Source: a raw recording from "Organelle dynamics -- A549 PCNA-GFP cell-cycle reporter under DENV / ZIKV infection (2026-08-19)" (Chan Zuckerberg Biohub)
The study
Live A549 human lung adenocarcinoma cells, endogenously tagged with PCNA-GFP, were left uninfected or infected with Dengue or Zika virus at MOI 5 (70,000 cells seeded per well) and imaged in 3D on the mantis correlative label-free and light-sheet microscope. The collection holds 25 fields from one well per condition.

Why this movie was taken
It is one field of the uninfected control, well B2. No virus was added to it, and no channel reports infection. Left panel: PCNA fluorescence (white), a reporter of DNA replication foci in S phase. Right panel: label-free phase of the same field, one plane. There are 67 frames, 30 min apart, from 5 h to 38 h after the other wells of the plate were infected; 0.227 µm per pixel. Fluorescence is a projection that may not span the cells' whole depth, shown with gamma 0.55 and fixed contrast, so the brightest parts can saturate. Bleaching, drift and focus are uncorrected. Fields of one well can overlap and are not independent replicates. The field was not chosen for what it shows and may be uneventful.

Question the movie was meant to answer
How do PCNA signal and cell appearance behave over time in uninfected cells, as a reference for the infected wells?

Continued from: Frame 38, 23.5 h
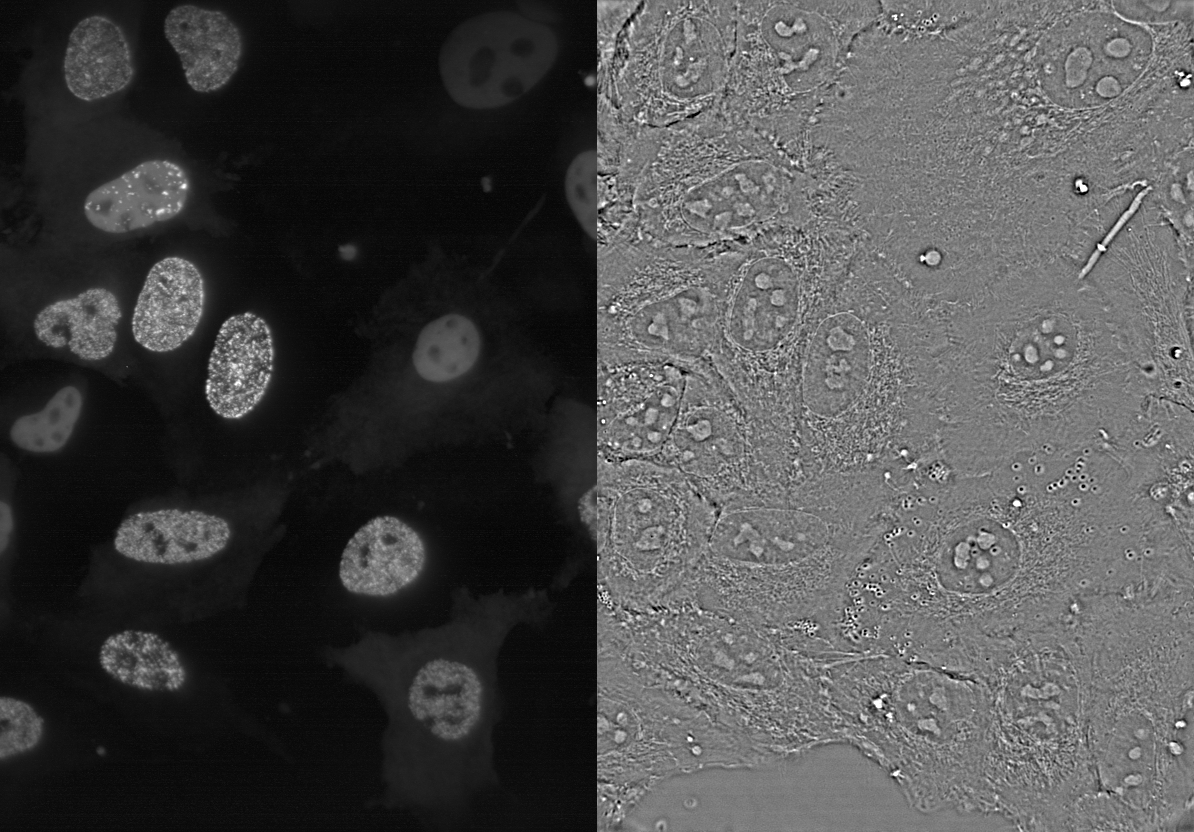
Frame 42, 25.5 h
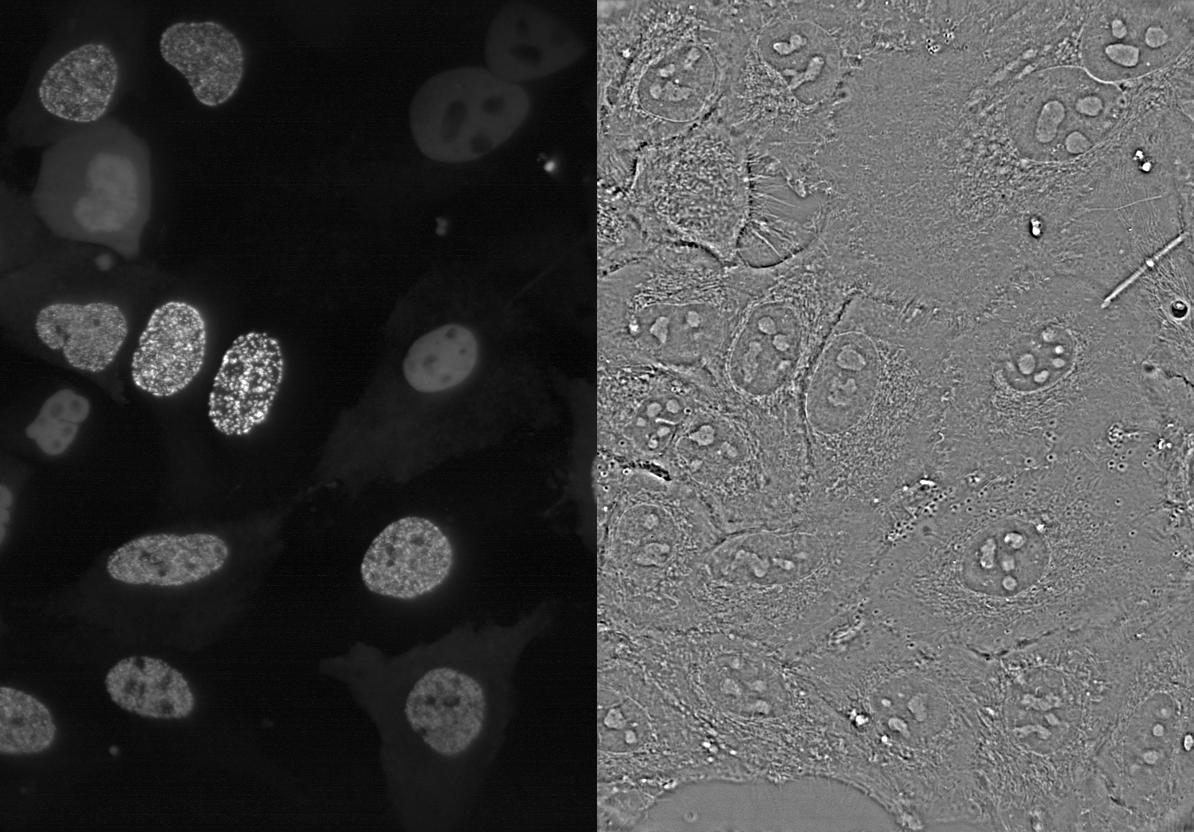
The upper cell that was finishing replication at 23.5 h completes a short G2 and enters mitosis. Only tiny PCNA spots remain at 24.0 h and the nucleus is smooth by 24.5 h. At 25.0 h the cell edge withdraws, and by 25.5 h the cell pulls in on retraction fibres. PCNA now fills its cytoplasm while a blurred nuclear pool persists and the nucleoli no longer stand out in phase, so the envelope has probably just broken down. Its G2 of about 1.5–2 h is at or below the short end of the range seen here.

The right-hand of the two brightest left-centre nuclei moves into later S: its fine foci coarsen into large clusters with dark gaps, as replication becomes confined to fewer domains. Its neighbour's foci also sharpen, but remain dense. The two lower nuclei shift from patchy to finer, more even foci, probably as more early origins fire.

The droplet-bearing nucleus is still replicating after about 8.5 h. The smooth right-centre nucleus, probably a 21.0 h daughter, remains in G1.

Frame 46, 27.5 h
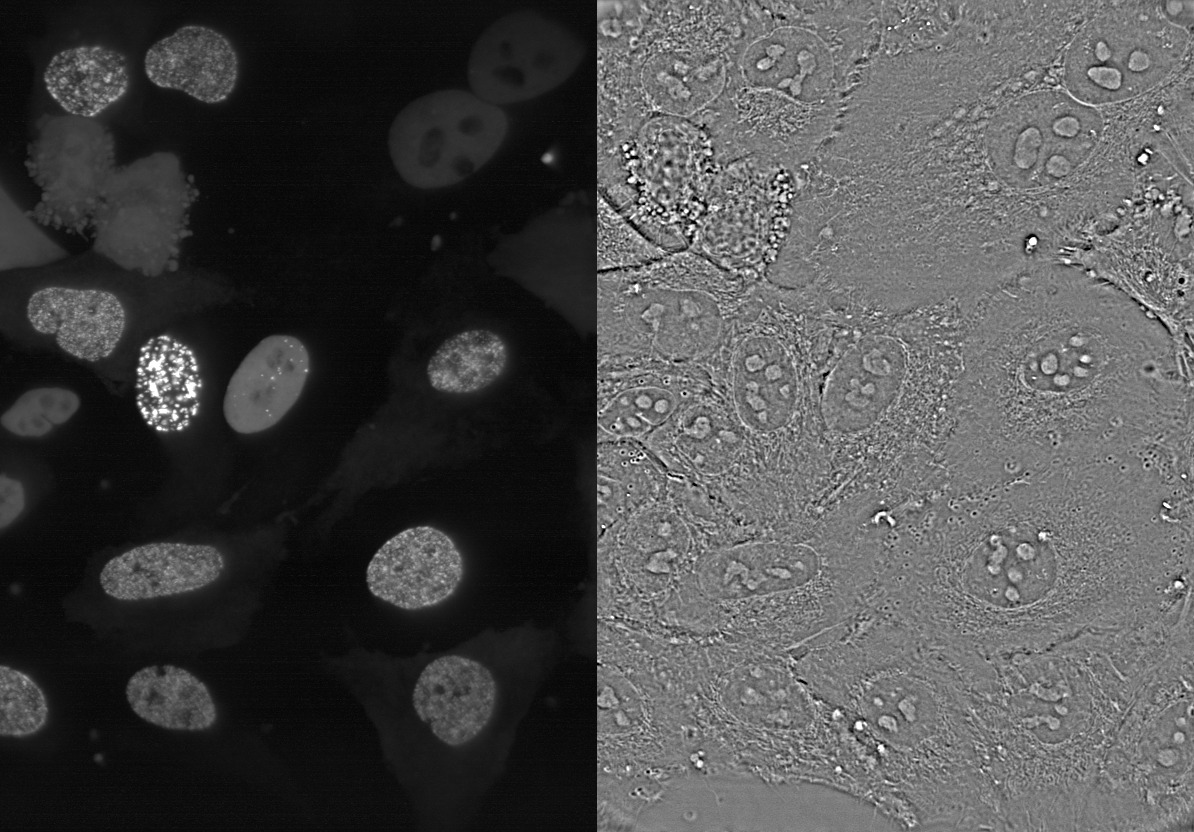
The right-hand of the two brightest left-centre nuclei finishes copying its genome. Its PCNA clusters thin out by 26.5 h, a soluble pool rises between the remaining ones at 27.0 h, and by 27.5 h only pinpoint spots are left. Clamps released from completed domains probably feed that pool. This is the oval nucleus that began S at about 8.5–9.0 h, so its S phase lasted about 18.5 h yet still ended with the normal late pattern and abrupt unloading. Its left neighbour, the lower member of the former touching pair, follows as its dense foci fuse into large clusters about 13 h after it entered S.

The upper-left mitotic cell is compact at 26.0 h and has two daughters by 26.5 h. They still bleb at 27.5 h with nuclei barely discernible, so cortical relaxation and nuclear rebuilding lag behind division.

The right-centre nucleus turns mottled at 27.0 h and has clear foci by 27.5 h. If it is a 21.0 h daughter, its G1 lasted about 6 h. Cells at both side edges now show PCNA through the cell body, and the right one retracts on fibres, so both are probably entering mitosis.

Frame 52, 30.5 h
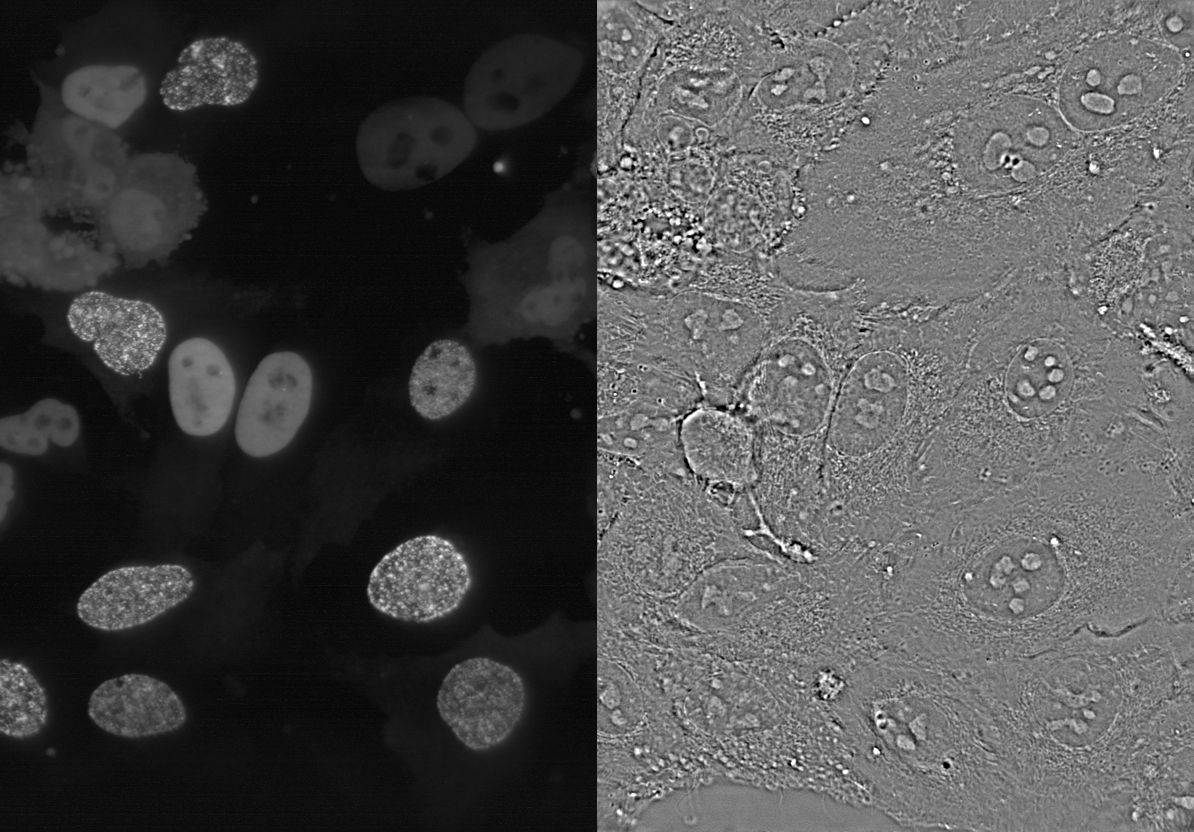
Both left-centre cells are now in G2. The left one holds large late-S clusters through 28.0 h, but by 28.5 h only scattered foci remain above a raised soluble pool, and by 29.0 h just a few spots. It began S at 14.0–14.5 h, so its S phase lasted about 15 h. Its right neighbour has been almost free of foci since 27.5 h. The top-left nucleus makes the same exit between 29.0 and 29.5 h; it is the 7.0 h daughter that entered S near 12.5 h, an S phase of about 17 h.

The right-edge cell did enter mitosis: PCNA already filled it at 27.0 h, it rounds by 28.5–29.0 h with a darker central band, probably the chromosomes, and blebs by 30.0 h. By 30.5 h it holds a re-forming, strongly lobed nucleus. Some 2.5–3 h from envelope breakdown to exit is longer than the roughly 1 h of earlier divisions. The upper-left daughters of 26.5 h have shown nuclei since about 28.0 h, one of them dumbbell-shaped, but still bleb, an unusually slow G1 start.

Below the left-centre pair, a PCNA-dark cell loses its distinct nucleoli at 29.5 h, shows a plate-like bar as it retracts at 30.0 h and rounds by 30.5 h, so it is almost certainly in mitosis; this again favours a missing tag over non-cycling. Foci in the large right-hand nucleus grow brighter, especially at its rim, suggesting progress toward later S.

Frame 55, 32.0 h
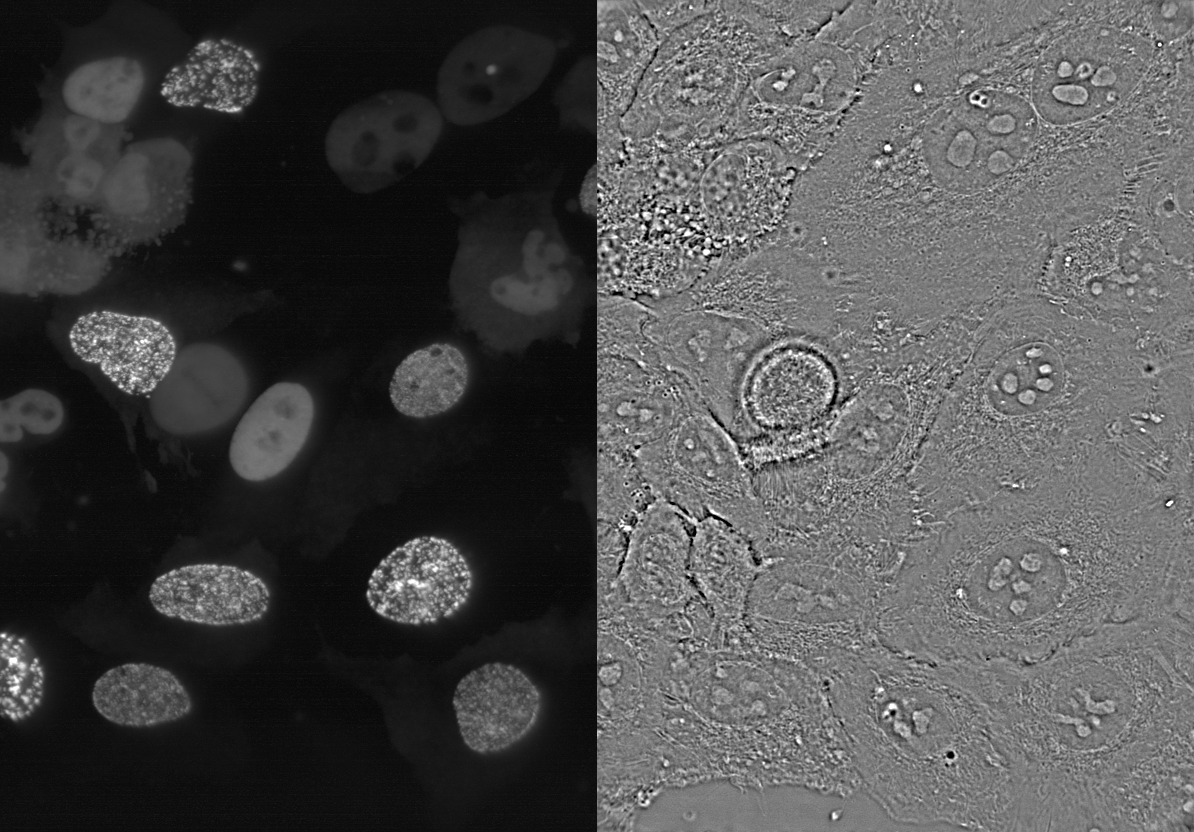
The left cell of the left-centre pair leaves G2 and enters mitosis. Its nucleus indents at 31.0 h. By 31.5 h PCNA has flooded the cytoplasm, leaving a mottled nuclear pool, and by 32.0 h the cell is round with a faint PCNA-poor band, probably the aligned chromosomes. Having finished S near 29.0 h, it had a G2 of about 2.5 h. Its neighbour left S about 1.5 h earlier but is still smooth, so G2 length varies between cells.

The PCNA-dark cell that rounded at 30.5 h flattens again, and by 31.5 h holds a nucleus with several small nucleoli, as in a newborn daughter. Only one such nucleus can be made out; the other daughter may lie beneath the left-centre cell, or division may have failed. A different dark cell just below it divides clearly: it retracts on fibres with a plate-like structure at 31.0 h, rounds at 31.5 h and forms two daughters by 32.0 h.

Replication matures elsewhere. The lower-left-edge and large right-hand nuclei concentrate PCNA into larger clusters, while the elongated lower nucleus gains rim foci, suggesting mid S. The upper-left daughters still bleb.

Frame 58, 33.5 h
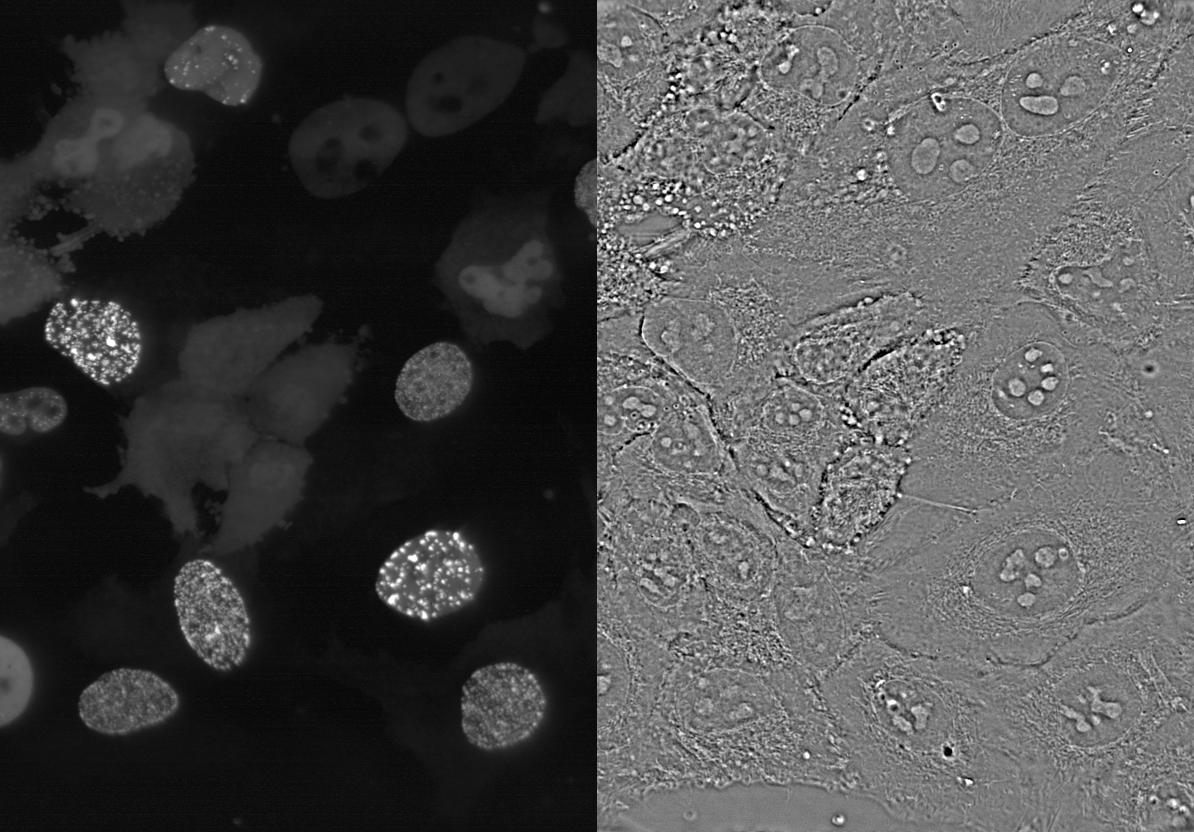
Three G2 cells divide within about an hour and a half. The left cell of the left-centre pair, in metaphase at 32.0 h, has two daughters by 32.5 h. Its neighbour is still smooth at 32.0 h, but by 32.5 h its envelope has broken down and PCNA fills the cell. It is rounded with a PCNA-poor central band, probably the chromosomes, at 33.0 h and is two blebbing daughters by 33.5 h. Having left S near 27.5 h, it had a G2 of about 5 h, twice that of the cell beside it, yet its mitosis was not slow. The top-left cell, out of S by 29.5 h, rounds by 32.5 h and appears divided by 33.0 h.

The lower-left-edge nucleus unloads its large clusters by 32.5 h and enters G2 after an S phase of about 12.5 h. The upper replicating nucleus follows, with only scattered, mostly peripheral spots above a rising soluble pool by 33.5 h. The large right-hand nucleus, that of the droplet-bearing cell, reaches a clear late-S pattern. The small left-edge nucleus gains faint foci at 33.5 h, probably starting S; traced back to the left-edge division near 15.5 h, its G1 lasted about 18 h, the longest here.

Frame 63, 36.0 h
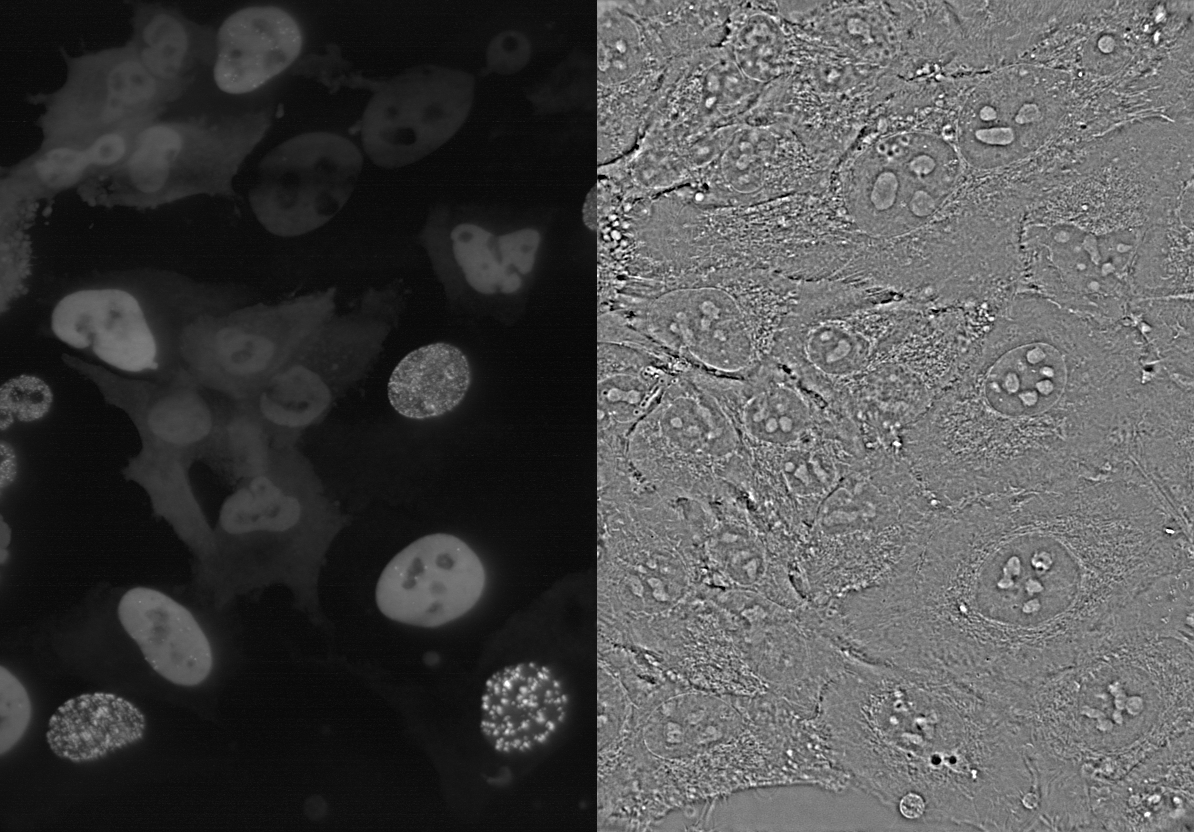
Three more nuclei finish S phase and enter G2, each unloading its clamps within about an hour. The large right-hand nucleus loses its large clusters between 33.5 and 34.0 h, leaving only a few spots. The left nucleus shows fewer clusters above a rising soluble pool at 34.5 h and is smooth by 35.0 h. The elongated lower nucleus coarsens through 35.0 h, keeps sparse spots at 35.5 h and is smooth by 36.0 h. The upper nucleus, already finishing, is almost smooth from 34.0 h.

The four left-centre daughters flatten as their dim nuclei re-form around nucleolar gaps, distinct in all four by about 35.0 h. PCNA lingers in their cytoplasm, so nuclear import probably trails envelope rebuilding. The right-edge daughter, further along, has a brighter lobed nucleus and dimmer cytoplasm. The upper-left daughters also bleb less and show clearer nuclei.

The lower-right nucleus reaches large late-S clusters by 36.0 h, and the small left-edge nucleus's foci strengthen, confirming S entry.

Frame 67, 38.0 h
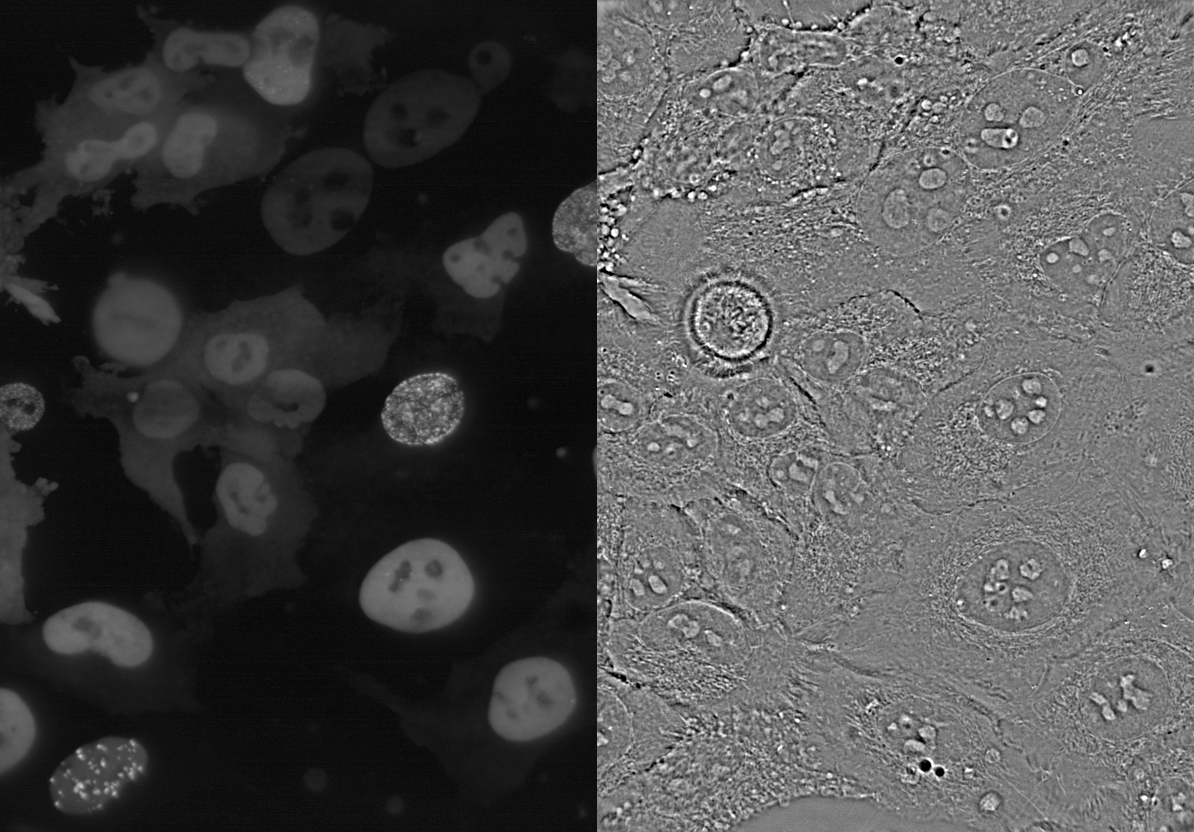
The left G2 cell reaches mitosis and two others finish S phase. Smooth since 35.0 h, the left nucleus deepens its indentation and turns mottled at 37.5 h, as chromatin condenses and excludes PCNA. By 38.0 h the cell is round, with PCNA throughout except a faint central bar, probably the metaphase plate, so its G2 lasted about 2.5–3 h. This is the lobed 14.0 h daughter, seen from birth to its own division in 24 h: about 6 h of G1, 15 h of S and the rest G2.

The lower-right nucleus loses its large late-S clusters within 30 min after 36.0 h, leaving scant spots. The lower-left nucleus coarsens and by 38.0 h keeps only sparse clusters above a rising soluble pool. The right-centre nucleus is also brightening toward larger foci.

Other G2 cells wait longer: the large right-hand and upper nuclei have not divided some 4 h after S, and the lower-left-edge nucleus about 5.5 h after. With the 5 h G2 of one left-centre cell, this makes G2 highly variable, though such waits are not clearly arrests. The left-centre daughters regain nuclear PCNA without foci, consistent with G1. Without virus, cells are still cycling at the end.

